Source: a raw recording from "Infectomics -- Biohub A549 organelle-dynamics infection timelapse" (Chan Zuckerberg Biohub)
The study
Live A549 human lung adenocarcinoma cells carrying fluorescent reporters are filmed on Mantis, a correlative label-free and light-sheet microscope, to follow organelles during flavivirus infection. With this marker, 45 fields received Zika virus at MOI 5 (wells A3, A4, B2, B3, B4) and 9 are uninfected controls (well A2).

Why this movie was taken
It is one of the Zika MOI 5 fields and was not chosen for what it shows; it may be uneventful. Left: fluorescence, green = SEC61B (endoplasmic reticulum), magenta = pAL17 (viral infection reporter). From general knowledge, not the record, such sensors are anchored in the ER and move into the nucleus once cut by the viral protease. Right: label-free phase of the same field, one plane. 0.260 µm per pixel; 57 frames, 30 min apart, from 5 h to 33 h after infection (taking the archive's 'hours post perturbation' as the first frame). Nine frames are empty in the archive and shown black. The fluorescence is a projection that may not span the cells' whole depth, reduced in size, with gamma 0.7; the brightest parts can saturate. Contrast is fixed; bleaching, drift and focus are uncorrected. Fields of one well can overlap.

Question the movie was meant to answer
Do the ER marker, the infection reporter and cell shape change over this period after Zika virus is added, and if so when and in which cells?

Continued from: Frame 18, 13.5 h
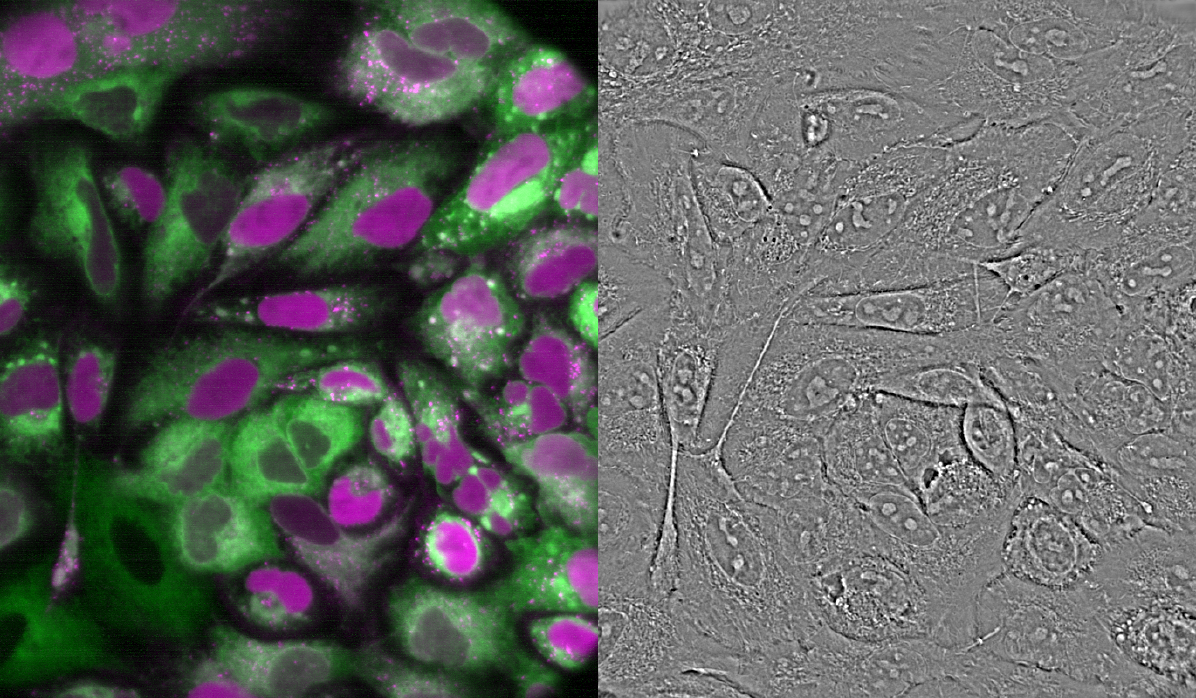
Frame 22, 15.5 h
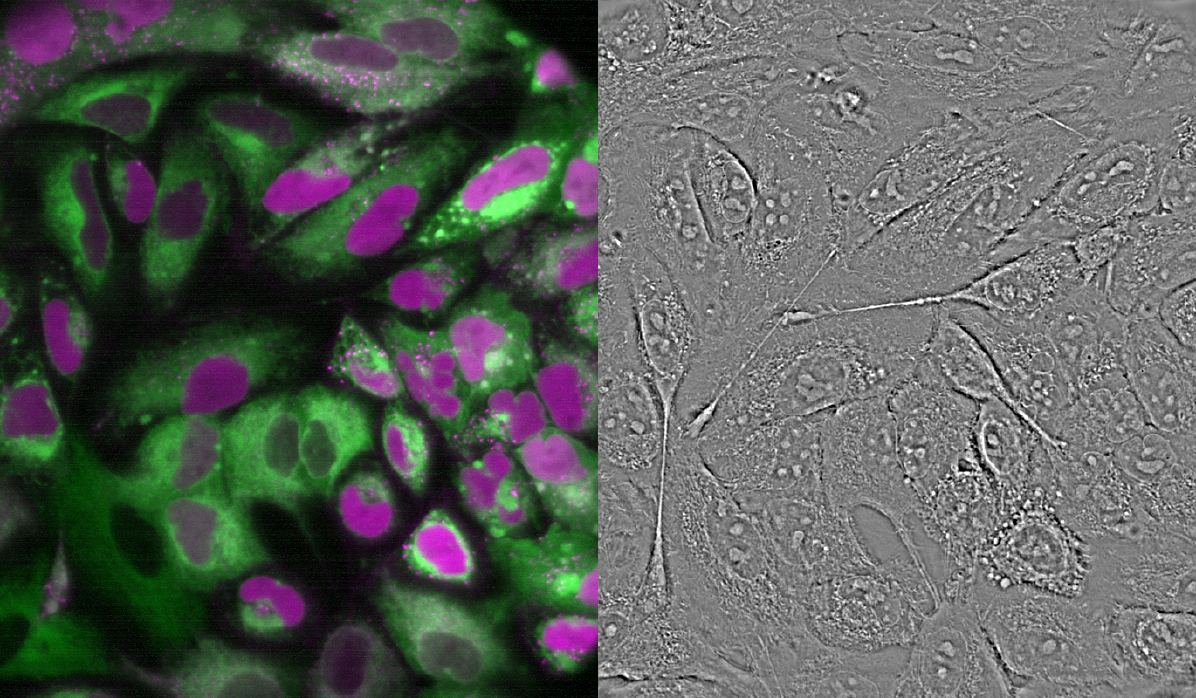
Most cells now hold their reporter mainly in the nucleus, while migration and nuclear reshaping continue and no clear new mitosis appears. The median nuclear-to-cytoplasmic ratio is about 3.0, and about four in five measured nuclei exceed 1.5, against fewer than one in ten in uninfected fields. Cytoplasmic puncta have faded too, but they also fade in uninfected cells by this time, so the nuclear ratio is the better sign of cleavage. A late and partial case is an upper-left nucleus that gains modest reporter from 14.0 h.

The contracted lower-right cell keeps an intact nucleus for two hours and grows angular by 15.0 h, so mitosis is unlikely and it is probably re-attaching. The cell with SEC61B blobs did not divide either: it spread by 14.0 h, then gathered SEC61B and reporter into a patch indenting its nucleus, probably ER remodelling.

Other lobed nuclei stretch and separate again as their cells change shape, while kidney-shaped nuclei persist, probably soft nuclei bent by cytoskeletal force or juxtanuclear ER. The tapered central cell has crawled toward the crowded cells while a long tail lags behind. A dim, low-SEC61B cell has also moved away from its neighbours.

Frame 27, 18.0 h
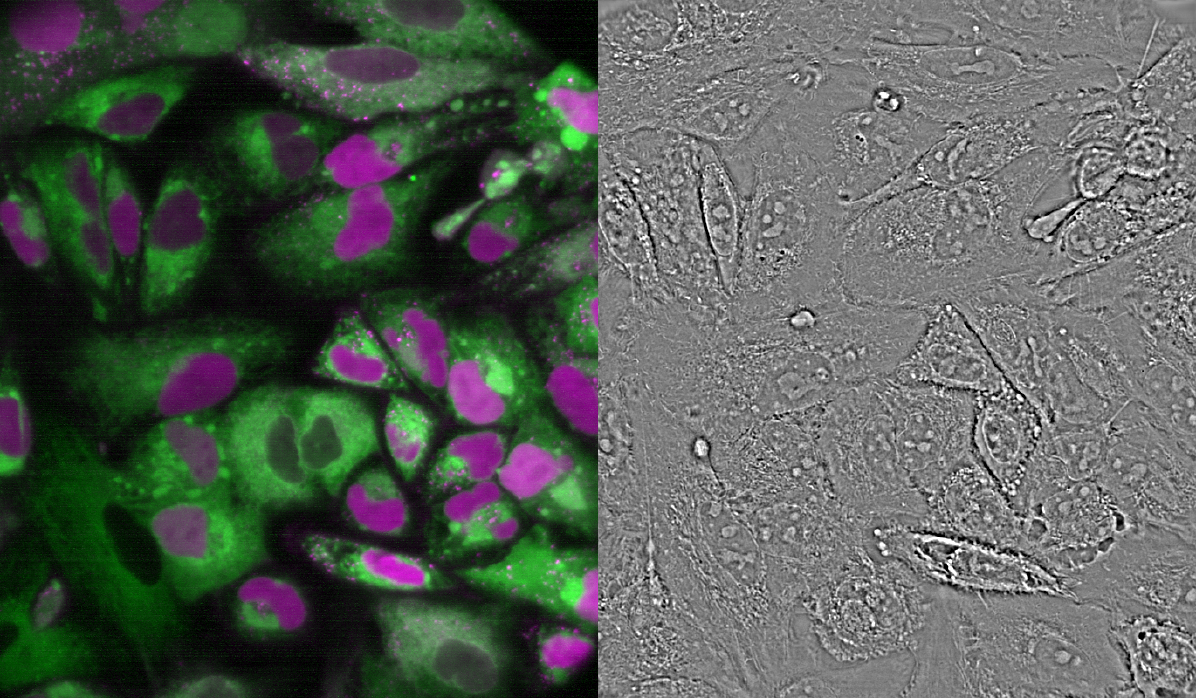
The SEC61B-rich cell at the upper right undergoes the main local change. Its nucleus, reporter-rich for hours, dims slightly at 16.5 h and is gone by 17.0 h, when reporter fills the whole still-elongated cell. The cell then contracts and by 18.0 h is a knot of phase-bright lobes with a club-shaped process and no clear nucleus. So abrupt a mixing fits envelope breakdown at mitotic entry, and similar ragged cells here later divided. Envelope rupture in a dying cell remains possible; paired nuclei would decide.

The contracted lower-right cell has re-spread into a long spindle with an intact nucleus, confirming re-attachment. Its nuclear reporter stayed bright as the cell flattened, as expected if the reporter had been cleaved rather than merely stacked by rounding. A small central spindle cell shows the reverse, its nuclear reporter dimming beneath SEC61B.

Both long-tailed cells move on and lose their tails, probably by retraction or breakage, one leaving small phase-bright remnants. Crowded nuclei keep reshaping. Across the field, nuclear reporter remains three to four times the cytoplasmic level, whereas uninfected nuclei stay below 1. The middle pair of SEC61B-rich sisters is the exception, at about 0.7, with an even ER.

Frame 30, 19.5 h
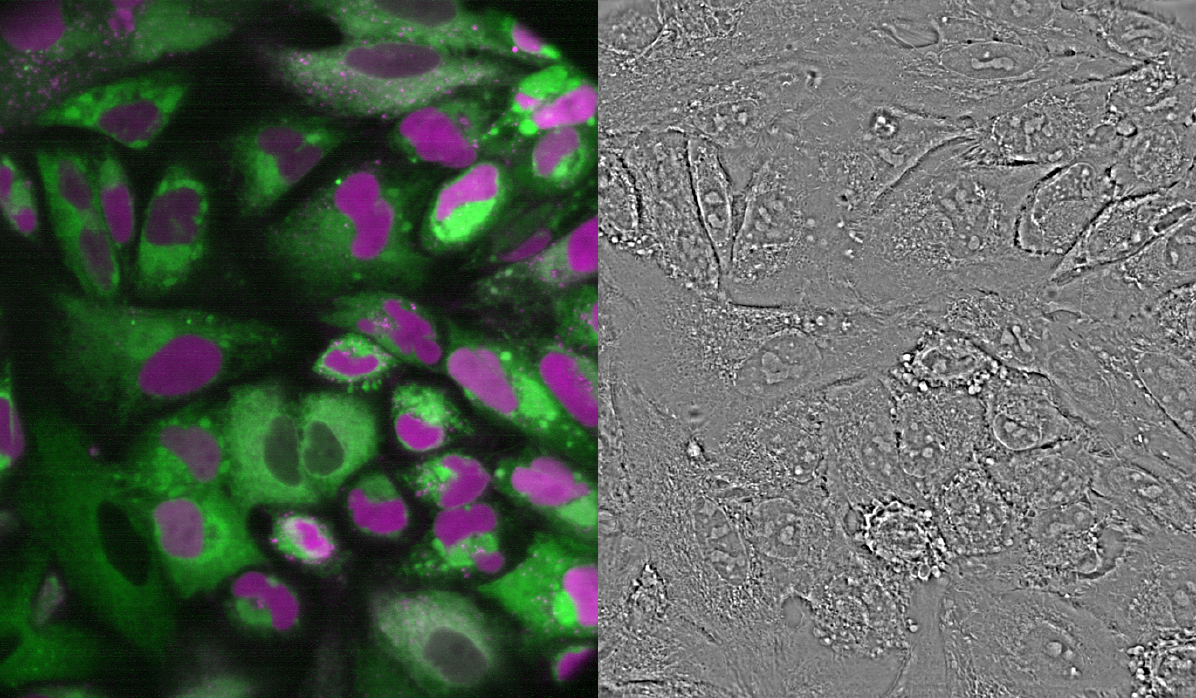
The upper-right SEC61B-rich knot was in mitosis, not dying: by 18.5 h two cells with separate nuclei lay where it had been, and their nuclear reporter, faint at first, was bright by 19.0 h. This fits already cleaved, soluble reporter being re-imported through rebuilt envelopes. It also shows that a cell with strong nuclear reporter can still divide. Both daughters gather SEC61B beside the nucleus. In the larger one it forms a dense mass that indents the nucleus. The mother carried a similar mass for hours before dividing, so the daughter has probably inherited or rebuilt it, which favours a persistent remodelled ER over ordinary regrouping. Below them, a neighbour's nucleus narrows to a sliver, probably squeezed or turned.

The long spindle cell contracts for a second time, becoming rounded and knobbly, probably blebbing, by 19.5 h. Its nucleus stays distinct and reporter-bright, so mitosis is unlikely; detachment, stress or early death remain open. The small central cell whose nucleus had dimmed regains a clear reporter-filled nucleus without dividing, so ER overlap probably caused the dimming. Its triangular neighbour shrinks and sprouts SEC61B-containing protrusions. The field's median nuclear ratio is now about 4.6.

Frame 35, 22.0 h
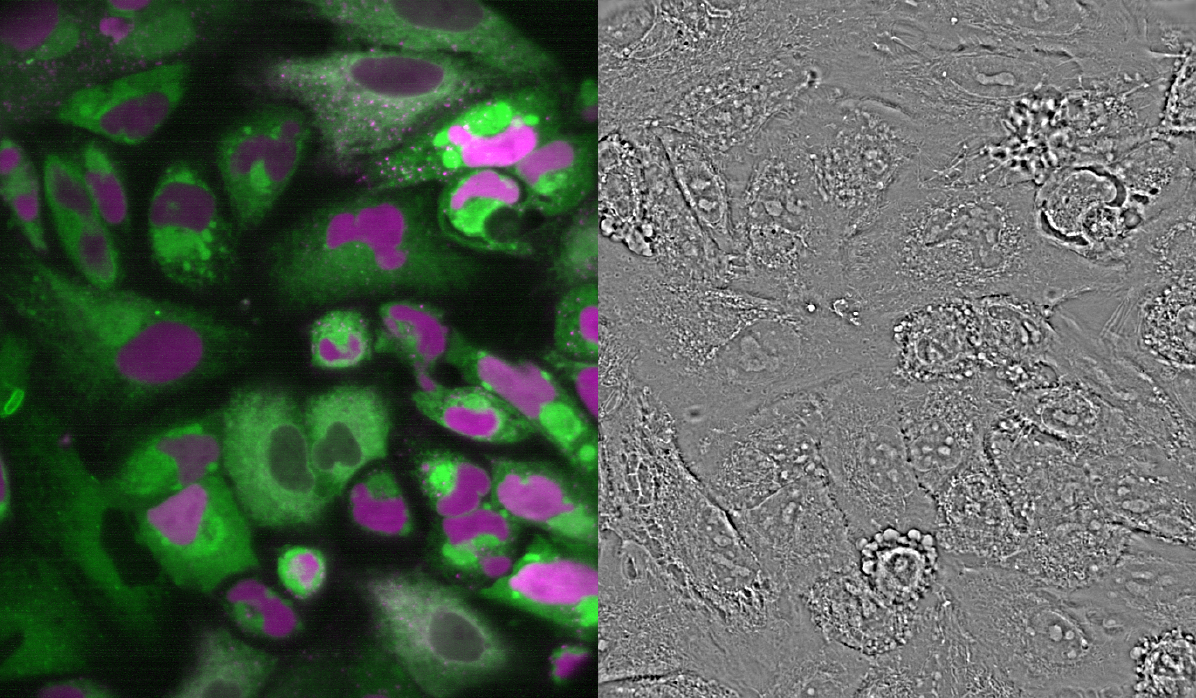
Local cell loss and possible engulfment now stand out at the upper right. The low-SEC61B neighbour with the sliver nucleus widens briefly at 20.0 h, then loses its visible nucleus and contracts into a small granular body by 20.5–21.0 h. By 21.5 h the larger SEC61B-rich daughter extends a thin SEC61B-containing rim around a dark, rounded space there, its nucleus bent into a crescent. It may be engulfing a dying or detached neighbour, although a vacuole or simple overlap is possible.

Just above, a cell's large reporter-filled nucleus shrinks to a small remnant between 20.5 and 21.0 h as its edges retract, and a lobed phase knot appears nearby. Earlier ragged knots proved mitotic, so death is not established.

The twice-contracted spindle cell is now a small sphere ringed by blebs, with SEC61B overlapping a compact nucleus. Sustained blebbing makes death more likely, but it remains attached. The triangular central cell has also rounded around a notched nucleus. At the left edge, one cell blebs from about 21 h but keeps its nucleus, and lower down SEC61B outlines a first vacuole. Most nuclei still hold about four times the cytoplasmic reporter, so these changes arise in cells with probable protease activity.

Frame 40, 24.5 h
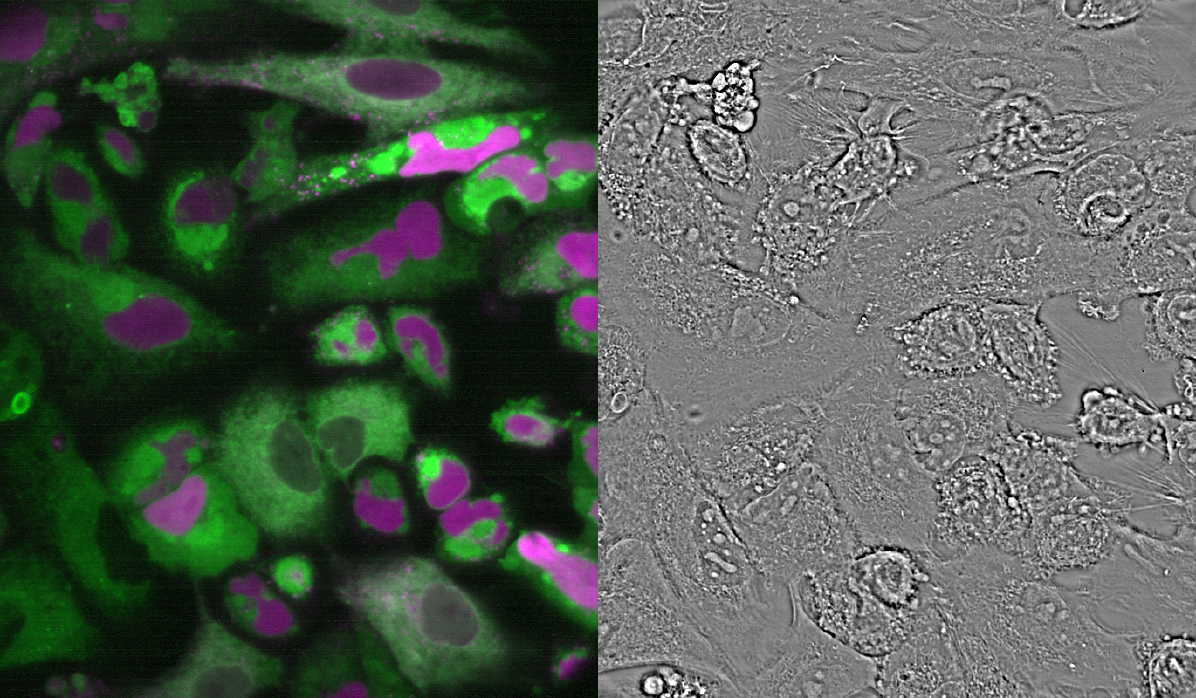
The strongest case for death so far is an upper-left cell. Between 22.0 and 22.5 h it collapses from a spread cell into a phase-bright, lobed knot. It keeps SEC61B in ragged lobes but produces no daughters through 24.5 h, whereas earlier mitotic knots resolved within about an hour. Its nuclear-to-cytoplasmic reporter ratio had climbed from about 1 at 14.5 h to 3 at 18 h and 4.4 at 22.0 h, so reporter transfer preceded the collapse by hours. Apoptosis after infection is probable, though other causes of death remain possible.

Contraction then spreads abruptly between 24.0 and 24.5 h. In the right-hand crowd, one cell shrinks around its still reporter-filled nucleus and neighbours pull back, leaving bare space crossed by retraction fibres. Upper centre, another cell draws in on radial fibres and its nuclear reporter fades; this could be mitotic entry or damage.

The blebbing sphere loses most large blebs as its nuclear signal shrinks and dims, so leakage or ER overlap are possible. At the upper right, the dark round space persists in a SEC61B-rich notch, consistent with engulfment but unproven. The two central sisters still have spread bodies, even ER and dim nuclei (ratio about 0.75), like uninfected cells.

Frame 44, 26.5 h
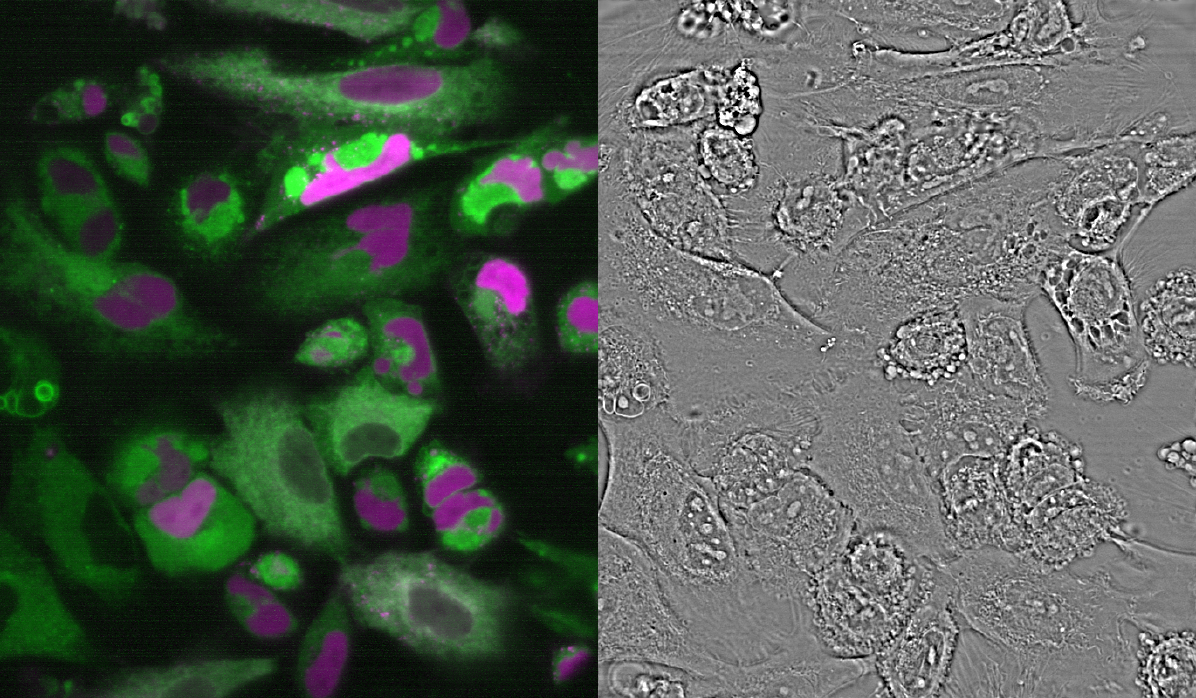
Contraction continues, and several cells now show severe ER and nuclear disorder. The crowded cell that shrank at 24.5 h rounds up at the right edge as a granular, blebbed body by 25.0 h, probably dying. The upper-centre contracted cell stays angular and yields no visible daughters, making mitosis less likely. Beside the persistent upper-left knot, a second cell rounds up by 25.5 h but keeps a reporter-positive nucleus.

A spread, elongated cell at the top converts late: its nuclear-to-cytoplasmic reporter ratio rises from 1.0 at 24.5 h to 2.5 at 26.5 h as the nucleus brightens and the cytoplasm dims. It does not round up, so cleavage is the likelier cause, perhaps after a second round of infection or a slow first one.

At the left edge, more SEC61B-lined vacuoles come into view. In other work, Zika drives extensive ER-derived vacuolation (reviewed in PMC6971992); that may apply here, although stress could also cause it. The bright SEC61B-rich cell shortens as its ER blobs consolidate beside a bent nucleus.

In the central pair, one nucleus nearly disappears beneath SEC61B, while its neighbour acquires small round reporter-filled bodies, perhaps micronuclei or connected lobes.

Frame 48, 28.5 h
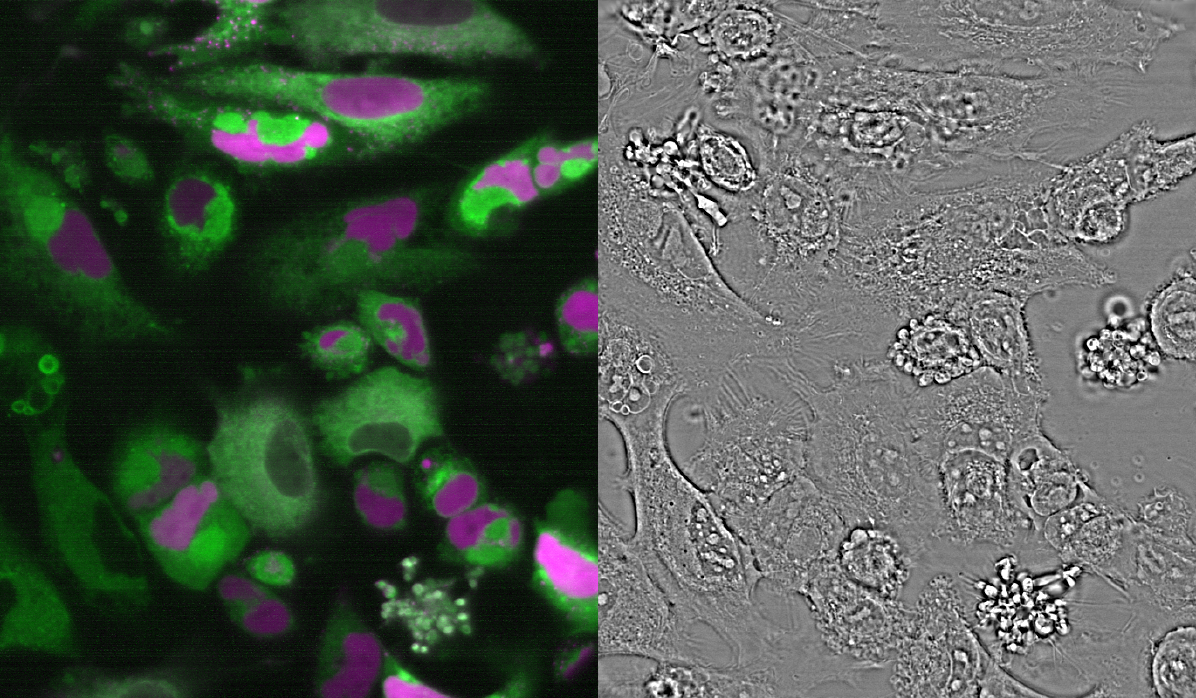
Cell death has become the dominant activity, with three fairly rapid collapses. At the upper left, a cell or close pair with two reporter-filled nuclei is spread at 26.5 h but a blebbed knot by 27.0 h, and no daughters follow. In the right-hand crowd, a contracted cell is full of vacuoles at 27.0 h, then rounds up and blebs as its bright nucleus shrinks at 27.5 h. By 28.0 h it is a cluster of vesicles with almost no nuclear reporter; a small reporter-bright body at its edge at 28.5 h may be a condensed nuclear remnant. Near the bottom, a flat SEC61B-rich cell still has a smooth nucleus at 27.5 h, yet is broken into SEC61B-containing bodies by 28.0 h. This fragmentation resembles apoptosis, but its nuclear ratio was still only about 0.7 at 27.5 h, so cleavage did not visibly precede death.

The central cell's obscured nucleus reappears as a small reporter-filled sliver while blebbing continues. Its neighbour's round bodies draw back against the curved nucleus, favouring connected lobes over micronuclei. The late-converting cell at the top continues, its ratio now about 3.2 in a spread body. Most other surviving nuclei stay reporter-rich; the two central sisters do not.

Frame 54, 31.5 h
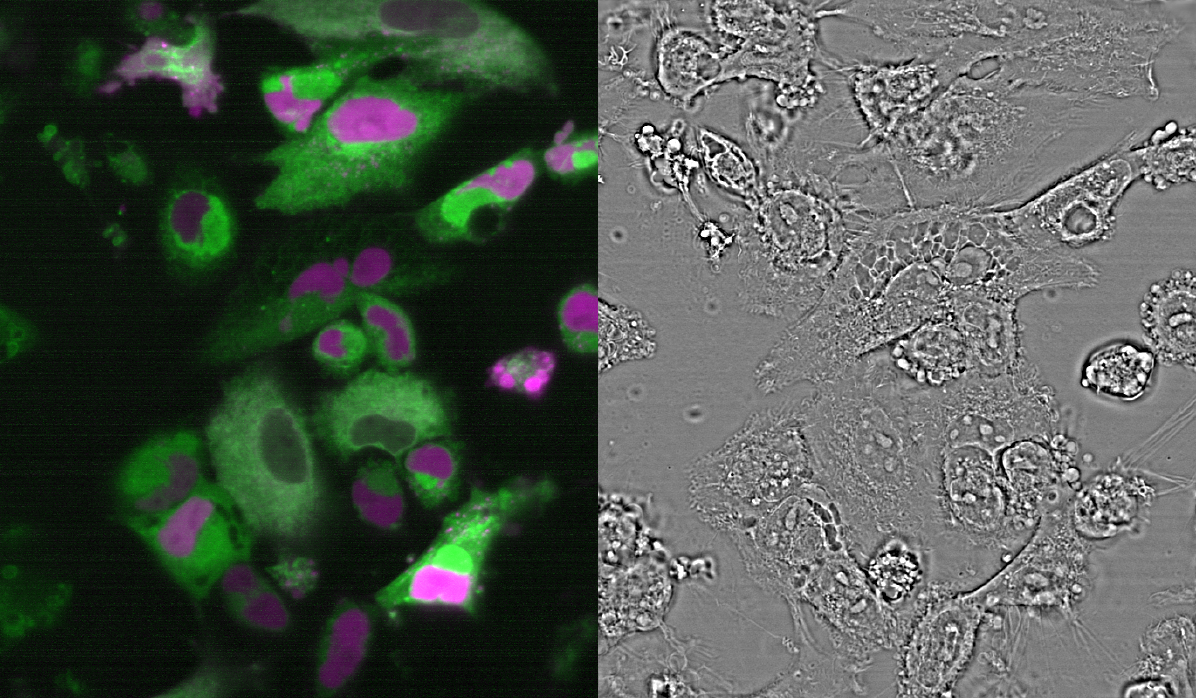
Death continues while survivors remodel. The spindle cell that contracted twice and spent hours as a blebbing sphere near the bottom finally breaks into SEC61B-positive bodies by 29.5 h, confirming its death. Near the right-hand crowd, a cell contracts by 30.0 h with reporter in a tail outside its dim nucleus; by 31.5 h a granular body remains in phase but its fluorescence is mostly gone, suggesting membrane failure. At the upper left, a reporter-bright nucleus shrinks at 31.0 h, then reporter fills a ragged, blebbed body by 31.5 h; envelope rupture in death is likely, but mitosis is not excluded. At the left edge, one cell has rounded on retraction fibres by 29.5 h, and the long cell beside it vanishes between 30.0 and 30.5 h, probably by detachment.

The 28.5 h vesicle cluster loses the small reporter body at its edge by 29.5 h, yet reporter-bright bodies fill that spot from 30.0 h; retained fragments or a second dying cell are possible.

The upper-central cell's honeycomb of phase compartments grows, with faint SEC61B mesh and a split-looking nucleus, suggesting extensive vacuolation. The late-converting cell nearby reaches a nuclear ratio of about 7, its nucleus half again as bright as at 28.5 h, which strongly favours cleavage.

